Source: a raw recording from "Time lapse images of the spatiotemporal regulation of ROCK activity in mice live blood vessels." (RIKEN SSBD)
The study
Subcutaneous arterioles of living mice were imaged by two-photon microscopy before and after focal laser ablation, a model of vasospasm. Mice carried FRET biosensors for ROCK, ERK or PKA, or a smooth-muscle calcium sensor; some received fasudil, hexamethonium, atropine or PBS.

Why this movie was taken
It is one recording of the PBS (vehicle) group with the ROCK sensor, for comparison with drug-treated mice. Top: grey, total sensor fluorescence (structure, not activity); blue, second harmonic of collagen or striated muscle (inferred). Bottom: FRET/CFP ratio over its baseline, blue 0.8, green 1.05, red 1.3 (higher = more ROCK activity); dim where signal is weak, grey where saturated. One optical plane, 145 x 36 µm, 5.01 s apart, 0-189 s. Frames 1-10 are baseline, 11-14 are black (no images); ablation fell in this pause (inferred, not filmed) and imaging resumes at frame 15 (68 s). Many cell types carry the sensor. The ratio is unreliable in burned tissue and flowing blood; focus shifts can change it by several percent. No motion correction. Oblique lumen streaks are probably blood cells.

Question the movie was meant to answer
Does ROCK activity or the vessel's shape differ after focal ablation, and if so where and when?

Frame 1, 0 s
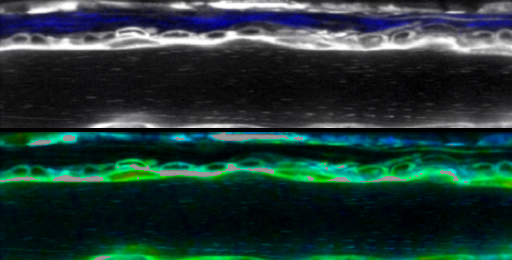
This is a living arteriole cut lengthwise, its lumen open and perfused. Passing cells, probably blood cells, leave short streaks along its axis. A thin, continuous, sensor-rich layer lines the blood, probably endothelium. The dim lens-shaped profile within it is likely a flattened nucleus that excludes the sensor. Just outside, the row of rounded, bright-rimmed profiles fits smooth muscle cells that wrap the vessel and so appear in cross-section. Collagen of the adventitia probably gives the second-harmonic band beyond, with other sensor-bearing cells outside it. The opposite wall is only partly in view.

Arterioles set flow by changing muscle tone. Calcium activates myosin light-chain kinase, while ROCK, downstream of RhoA, inhibits myosin phosphatase and so sustains contraction at a given calcium level. In endothelium, ROCK also regulates cortical tension and barrier function. The experiment asks whether a focal burn raises ROCK activity and narrows the vessel; with only PBS given, the response should be free of drug inhibition.

For now the vessel looks uninjured and unconstricted. Wall ratios sit mostly near baseline, somewhat higher in the lining than in many outer cells. One frame cannot show whether that difference reflects ROCK activity, and saturation hides stretches of the lining.

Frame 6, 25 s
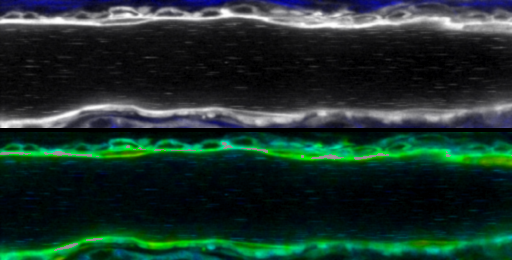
The arteriole stays open and perfused, with no sustained constriction and no clear rise in ROCK activity. Both walls move the same way, and the smooth muscle profiles keep their order, so the tissue is probably being carried by breathing, body movement or drift. The gap between the walls varies by roughly a tenth from frame to frame without a trend. Pulsation or small changes in the plane cut through the vessel could both cause this, so a later narrowing must exceed it and persist.

The opposite wall is now in view: a continuous lining bulges over a cell with a dark interior, probably another smooth muscle cell, with collagen signal beyond. Both linings stay near or slightly above baseline ratio. The lens-shaped endothelial profile thins but keeps its higher ratio, suggesting a stable local offset rather than a ROCK pulse. Less of the lining saturates, probably because focus shifted.

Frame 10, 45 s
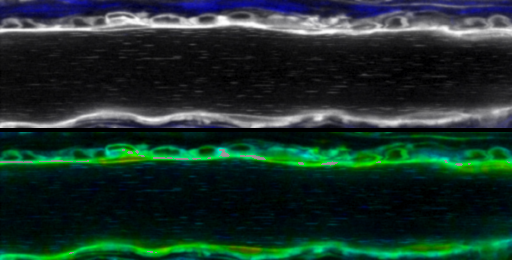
The arteriole ends its baseline still open and perfused, with no focal ROCK response and no spasm. The near wall and its smooth muscle row shift gradually toward the lumen, while the opposite wall moves less, so the gap narrows by only several percent, within the earlier variation. Rounder smooth muscle profiles and an extra sensor-bearing strand outside the wall come into view, so the plane is probably cutting the vessel at a slightly different level, not showing cells contracting.

The opposite lining now rises more clearly over cells with dark interiors, supporting smooth muscle beneath endothelium. Its thin, lens-shaped thickenings, probably endothelial nuclear regions, have higher ratios, like the one in the near wall. This recurrence favours a regional sensor offset, though locally higher ROCK activity remains possible. Several smooth muscle rims also drift slightly upward in ratio; with the plane shifting, this is too small to call activation before injury.

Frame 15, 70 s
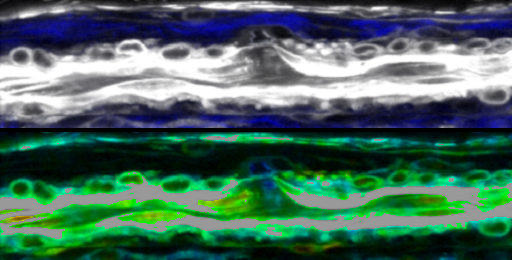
The arteriole has gone into severe spasm during the unfilmed pause. The open lumen has collapsed to narrow slits, the passing-cell streaks are gone, and the outer wall has drawn in too. Smooth muscle and collagen are now visible on both sides, and the narrowing far exceeds baseline variation, so a focus shift alone is unlikely. The endothelium probably folds and bunches as its circumference shrinks, which would explain its thick, saturated bands.

The likely burn site is a dark, low-ratio gap through the near wall, where the lining is disrupted; that ratio is not trustworthy. Bright beads beside it may be blebs of damaged cells. Constriction spans the whole field, so contraction is not confined to burned cells.

Readable smooth muscle rims stay near baseline, with only patchy higher ratios, and much of the endothelium is unreadable. Spasm is thus established without a clear, widespread ROCK rise. Calcium-driven myosin activation probably starts it, with ROCK perhaps sustaining it later, but this movie does not show calcium.

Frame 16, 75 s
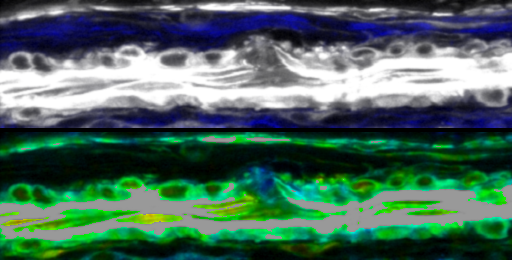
The arteriole is still tightening: in five seconds the remaining lumen closes further. Opposing linings now touch or merge just beyond the burn and along much of the other side, leaving only thin slits. The near-wall smooth muscle shifts inward slightly while the outer width changes little, so this step is mostly the endothelium being pressed and folded together. A small focus shift may exaggerate it. Closure this complete would nearly stop flow and limit bleeding.

At the burn, grainy sensor-bearing material now occupies the formerly dark gap, and the neighbouring beads are less distinct. Cell debris, wall tissue drawn inward or early platelet accumulation could each explain this; the frames cannot separate them. The ratio here stays low and untrustworthy.

Readable smooth muscle rims remain mostly near baseline. One lens-shaped endothelial region away from the burn looks higher, but such regions were already high before injury. Contraction is therefore still advancing without a clear ROCK rise in readable muscle.

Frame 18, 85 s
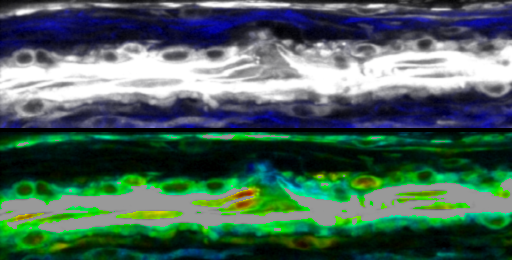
The arteriole is still tightening, and the first localised ratio rise appears beside the burn. Outer width falls by several percent on one side of the burn and by about a tenth beyond it, more than in the previous step, so muscle is still shortening along the whole field.

Two lens-shaped profiles in the bunched lining at the wound edge, probably endothelial nuclear regions, climb steadily over ten seconds, while similar profiles elsewhere change less or fluctuate. This goes beyond the regional offset suggested earlier and may report local ROCK activation by thrombin, stretch or damage signals. Because the profiles also enlarge and come into better view, a plane shift or injury effect on the sensor remains possible.

One smooth muscle cell just beyond the beads rises strongly. The other readable rims also edge up together, by about 4% over baseline. That could be weak ROCK activation in contracting muscle, but sensor-bearing cells outside the vessel rise about as much and the adjoining lining is very bright, so the shift is not specific to muscle.

Fine cross-ridges in the lining beyond the burn fit endothelial folding. The material in the wound forms a smoother wedge toward the lumen, perhaps compacted debris or an early platelet plug.

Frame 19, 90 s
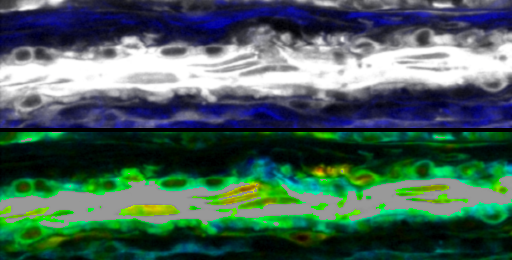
The arteriole holds its spasm: both walls shift together, the linings stay pressed, and no further narrowing stands out from this movement. Sustained muscle force probably keeps it shut.

The wound-edge endothelium no longer supports a continuing ROCK climb. The lens-shaped profiles there remain above baseline but drop slightly as they become thinner and more numerous. The raised smooth muscle cell beyond the beads also loses its clear outline and some of its ratio. Such changes in shape within five seconds suggest a shifted plane, so the earlier rise was probably at least partly a matter of sampling.

The beads beside the burn now reach higher ratios. ROCK drives membrane blebbing in other cells, but dying cells can also distort the sensor, so this is only suggestive.

The wedge in the wound narrows, and bright lining now separates it from a slender dark profile beneath, either residual lumen or an endothelial nucleus. Continued folding could explain this, as could the focus shift.

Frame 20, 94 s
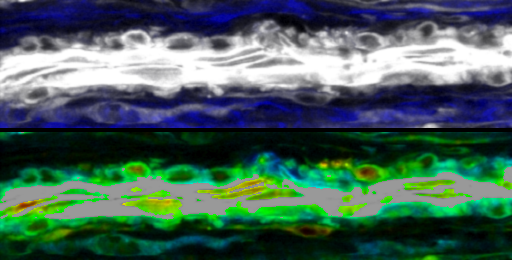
The arteriole stays in spasm. Opposing linings remain pressed together, with thin dark slits between the folds. Both walls move the same way, the near wall slightly further, so the vessel is no narrower. The slight difference is within baseline variation and does not show relaxation.

Two smooth muscle cells now stand out for their ratio: the one beyond the beads regains its outline and its high ratio together, and another, on the other side of the burn, comes into view as a full ring. Because the ratio returns with the cell's outline, its earlier fall was probably sampling, not ROCK switching off. Both are highest in their sensor-poor, probably nuclear cores, while their rims rise less and many neighbours stay near baseline. Patchy ROCK activation is possible, but a nuclear offset could contribute.

A lens-shaped endothelial profile far from the burn, already raised when imaging resumed, strengthens slightly, so high ratios were never confined to the wound edge. The beads' ratio eases, weakening the case for sustained ROCK-driven blebbing.

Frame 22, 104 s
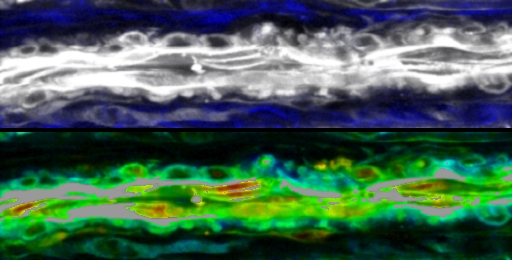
The arteriole stays in spasm, but it begins to loosen on both sides of the burn. A narrow lumen slit reappears between the opposing linings beside the burn, and a second opens farther along beyond it. The near muscle row holds still while the opposite wall shifts outward, widening the vessel by about 8%. That is small enough to be earlier variation, and the lining also dims, so a changed plane may help expose the gaps; slight muscle relaxation and loosening of the folds would look the same. A bright rounded body appears in the slit beside the burn and remains attached to the near lining by a thin strand. It could be an endothelial bleb, a fold cut across or an adherent blood cell.

The wound-edge endothelium now climbs in ratio over two successive steps. The lens-shaped profiles keep roughly the same form during the first, which revives the case for local ROCK activation that I weakened at 90 s. Similar profiles away from the burn also rise, so any response is not confined to the wound; less overlap from neighbouring lining could contribute. Smooth muscle rims drift back toward baseline, and one of the two high-ratio muscle cells eases, so the clearest rise is endothelial.

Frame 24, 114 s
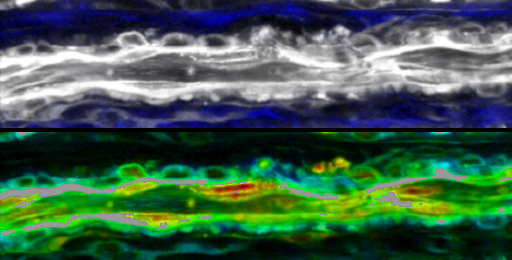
The arteriole begins to regain a perfused lumen. The slit beside the burn widens over two successive steps into a continuous channel, and fine streaks like those at baseline return inside it, so blood cells are probably moving again. This makes real reopening more likely than the simple plane change I considered at 104 s. The near muscle row stays still while the opposite wall keeps moving outward, on both sides of the burn; outer width is now about an eighth greater than at 94 s. Muscle is therefore probably yielding already, although much of the lumen's gain beside the burn still comes from the bunched lining thinning and unfolding. Easing muscle force and returning pressure could each drive this. The gap farther along beyond the burn enlarges slightly, but between the two openings the linings still converge.

The rounded body holds its position while streaks pass and its strand leaves view, so it is probably still anchored; it dims, as does a smaller body nearby.

The wound-edge endothelium keeps its high ratio and strengthens slightly, whereas lens-shaped profiles in the opposite lining rise, then ease. This favours local endothelial ROCK activation, though shifting folds still confound it. Smooth muscle rims are back at baseline on this side, so the small rise seen around closure has faded as reopening begins; cells outside the vessel fell too, so this cannot be credited to muscle ROCK. The beads rise again, but in damaged material this is weak evidence.

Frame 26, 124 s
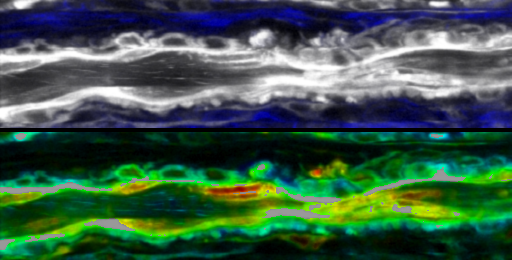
The arteriole reopens on both sides of the burn, faster on the side where flow had returned. There the lumen first clears further along the vessel, then widens sharply in the last five seconds, with more blood-cell streaks. The opposite wall's outward movement, under way since about 104 s, speeds up with its muscle layer, while the near wall barely moves. Muscle is probably yielding as the lining unfolds, perhaps pushed by returning pressure. A plane shift may exaggerate the gain. The gap farther beyond the burn also roughly doubles.

Next to and just beyond the burn, the linings still converge into a thick, saturated knot, so this segment remains tightly constricted. Blood may squeeze past outside this plane. The rounded body I considered anchored fades and disappears, either swept away or out of the plane.

Muscle rims in the widening segment stay near baseline, so this step of reopening shows no matching fall in ROCK activity. The wound-edge endothelium keeps its high ratio while the opposite lining's thickening rises, then eases, again favouring a local response.

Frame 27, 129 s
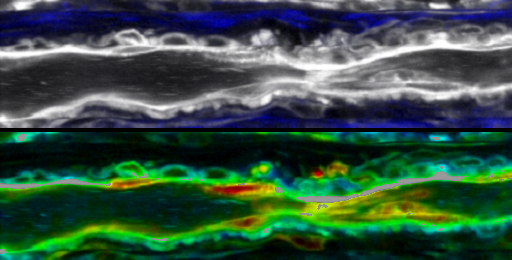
The arteriole keeps reopening, and relaxation now reaches the edge of the burn. On the side where flow had returned, the opposite lining and its muscle move outward again while the near muscle row stays almost still, so the lumen widens through muscle yielding as well as unfolding. The endothelium spreads into a thinner sheet: thick folds flatten, and much of the opposite lining drops out of saturation. Streaks now fill this wider channel, which tapers to a wedge at the burn.

The linings still meet there, but the knot is shorter and thinner. Farther beyond it, the gap that opened at 104 s has become a clear lumen about 6-9 µm wide, roughly a third of its baseline width. The opposite wall there also moves outward, though less than on the other side, while folds and lens-shaped profiles still crowd the opposite lining.

Readable muscle rims stay near baseline, so this relaxation still has no visible matching ROCK fall. The wound-edge endothelium remains high, and lens-shaped profiles in the opposite lining and farther along the near wall also rise. The endothelial response therefore looks less confined to the wound than I suggested at 124 s, although thinning and a shifted plane may contribute.

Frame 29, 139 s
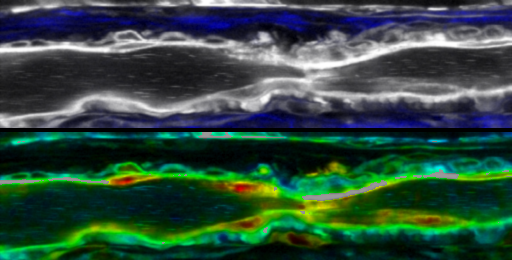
The arteriole widens further beyond the burn and regains visible flow there, reducing the spasm to a short waist at the injury. In this far segment, the folds first flatten toward the opposite wall, then a clear channel with blood-cell streaks extends back toward the waist. Its walls move outward only slightly during these ten seconds, so this gain comes mainly from unfolding, probably helped by returning pressure. The earlier-opened segment widens by about another tenth.

At the waist, the lining briefly thickens, then thins as a narrow slit reaches almost through the remaining bridge. Both walls still bow inward there, so contraction, swelling or damaged tissue may be holding this part narrow. Flow on both sides suggests some passage, perhaps outside this plane.

The wound-edge endothelium stays raised but its high-ratio area shrinks, while another lens-shaped profile farther along the near wall rises and the far segment's folds merge into one elongated, high-ratio profile, probably nuclear. The endothelial signal thus outlasts closure without tracking narrowing. Readable muscle rims remain mostly near baseline; the beads ease again.

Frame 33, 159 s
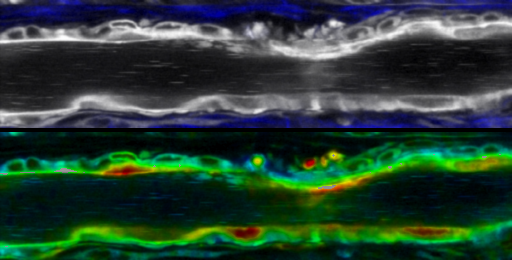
The arteriole opens through its last closed point, so blood can cross the injury along one continuous channel. The waist's slit first lengthens; by 149 s the opposite wall has straightened and moved outward, and hazy folds clear over the next ten seconds. Muscle on that side has probably yielded, with returning pressure flattening the endothelium. A faint band of haze still crosses the lumen, probably folds just outside the plane. The lumen there reaches roughly two-thirds of its neighbours' width, because the burned near wall still bulges inward; swollen or coagulated tissue, or muscle that cannot relax, could explain this. The neighbouring segments have themselves regained only about seven-tenths of their baseline lumen, so some tone probably persists along the whole field, unless the plane now cuts the vessel off its centre.

The raised wound-edge endothelium persists until 154 s, then vanishes as its lining becomes frayed, so this is probably loss from the plane or damage, not ROCK switching off. Profiles in the opposite lining and farther along the near wall stay high, and lining beyond the burn, partly freed from saturation, also reads high. Muscle rims remain near baseline during this opening. The beads rise again, still untrustworthy.

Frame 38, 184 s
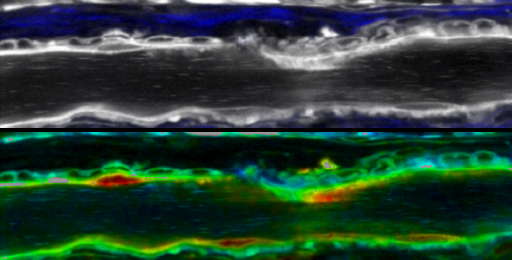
The arteriole stays open and perfused, but its recovery stalls. Both walls are carried the same way, so most of the movement is not dilation. The lumen dips by a tenth or more around 174 s and returns by 184 s on both sides of the burn, without net gain; a shifting plane or small changes in tone could cause this. Away from the burn it remains near seven-tenths of its baseline width, about 16-17 µm against 23-24, so dilation is incomplete. The burned near wall still bulges inward beyond its neighbours, which favours stiff, swollen or coagulated tissue over general spasm.

Small bodies cling to the frayed lining beside the bulge, then mostly leave view by 179 s, while a dim hazy deposit remains. Adherent platelets or endothelial debris are possible; no occluding clot forms in this plane. A raised-ratio patch returns within the haze by 169 s, then fades, supporting loss from the plane rather than ROCK switching off at 159 s.

The near-wall lens-shaped endothelial profile keeps its high ratio throughout while its outline stays recognisable, strengthening the case for sustained endothelial ROCK activation. The bulge's lining also stays high, while the opposite profiles flatten and ease slightly. Muscle rims remain within a few percent of baseline. Their only broad change was the small rise around closure, which cells outside the vessel shared.

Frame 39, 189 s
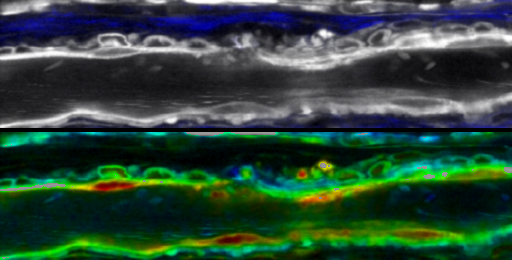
The arteriole ends the movie open but still narrower than at baseline, and blood flow slows at least momentarily. Near the burned wall's lining, blood cells now show as separate oval bodies instead of thin streaks, as expected when they move less during the scan. Streaks persist toward the opposite wall, and some there curve, so flow may speed up within the frame, perhaps with the pulse. Slower flow near the wall is also possible; one frame cannot show lasting slowing.

Beyond the burn, both linings thicken and the lumen narrows, while the outer wall draws in little. Smooth muscle profiles change outline together, favouring a shifted plane over renewed spasm. The bulge remains.

Lens-shaped endothelial profiles stay high in both linings, the opposite ones enlarging as they come into view. The high-ratio patch at the frayed wound edge strengthens again, so it comes and goes with the plane. Most muscle rims stay near baseline. The movie therefore shows spasm and incomplete recovery with at most a slight, transient rise in readable muscle that is not specific to muscle, and a probable but confounded endothelial rise.

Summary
An arteriole sets flow through smooth muscle tone: calcium drives myosin contraction, while ROCK can prolong it by inhibiting myosin phosphatase. Endothelium lines the lumen and must fold when the muscle shortens. From 0 to 45 s, the vessel was open and perfused. When imaging resumed after the unfilmed ablation, the whole visible length was in spasm, with folded linings pressed together and the near wall disrupted at the burn; closure deepened by 75 s and the outer wall drew in until about 85 s. Slits reappeared on both sides of the burn at 104 s, and blood-cell streaks returned by 114 s. From 104 s the opposite wall moved outward steadily on both sides while the folded endothelium opened out, faster on the side where flow returned first. Constriction shrank to a waist at the burn by 139 s, and the channel was continuous by 159 s. Recovery then stalled: at 184 s the lumen away from the burn was about seven-tenths of its baseline width, and the burned wall still bulged inward at 189 s. Lens-shaped, probably nuclear, endothelial regions rose in ratio from about 85-104 s and mostly stayed high. Readable muscle rims rose only about 4% around 80-85 s and were back at baseline by 114 s.

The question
The movie answers clearly for shape and partly for ROCK. The vessel was constricted along the field after ablation (70-104 s; compare 0 and 75 s), then reopened from 104 to 159 s, incompletely, leaving a local bulge (189 s). ROCK ratio probably rose in endothelium, both beside the burn and farther away. The best evidence is a near-wall profile, probably the same one, that is modestly raised at 0 s and much higher at 129 and 189 s, when the lumen is open. Readable muscle showed a small rise near maximal closure that faded as reopening began. Sensor-bearing cells outside the vessel changed similarly, so this may be an optical or tissue-wide shift; it neither establishes nor excludes muscle ROCK activation. Saturation, focus shifts and the unfilmed onset prevent firm timing, and one vehicle recording cannot show a drug effect.

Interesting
First, the spasm let go on both sides of the burn at about the same time (104-114 s), with the opposite wall moving outward as the endothelium unfolded, while the injured segment stayed shut longest. Returning pressure and muscle relaxation probably act together. I am moderately confident; fast volumetric imaging with flow and muscle-calcium measurements could separate them.

Second, the highest endothelial ratios lay in lens-shaped regions and outlasted the spasm. This could mean sustained ROCK activation after stretch or restored shear, or a nuclear sensor artefact. I am moderately confident of the rise, less of its cause. Endothelium-restricted sensor, a phosphorylation-dead control, fasudil and unsaturated stacks would test it.

Third, the burned wall kept bulging inward beyond its partly relaxed neighbours, and small bodies briefly clung to its frayed lining without forming an occluding clot in this plane. Coagulated or swollen tissue seems likelier there than persistent contraction, whereas the narrower lumen elsewhere may be residual tone; certainty is low. A vasodilator, platelet labelling and later histology could distinguish dead tissue, active muscle and thrombus.

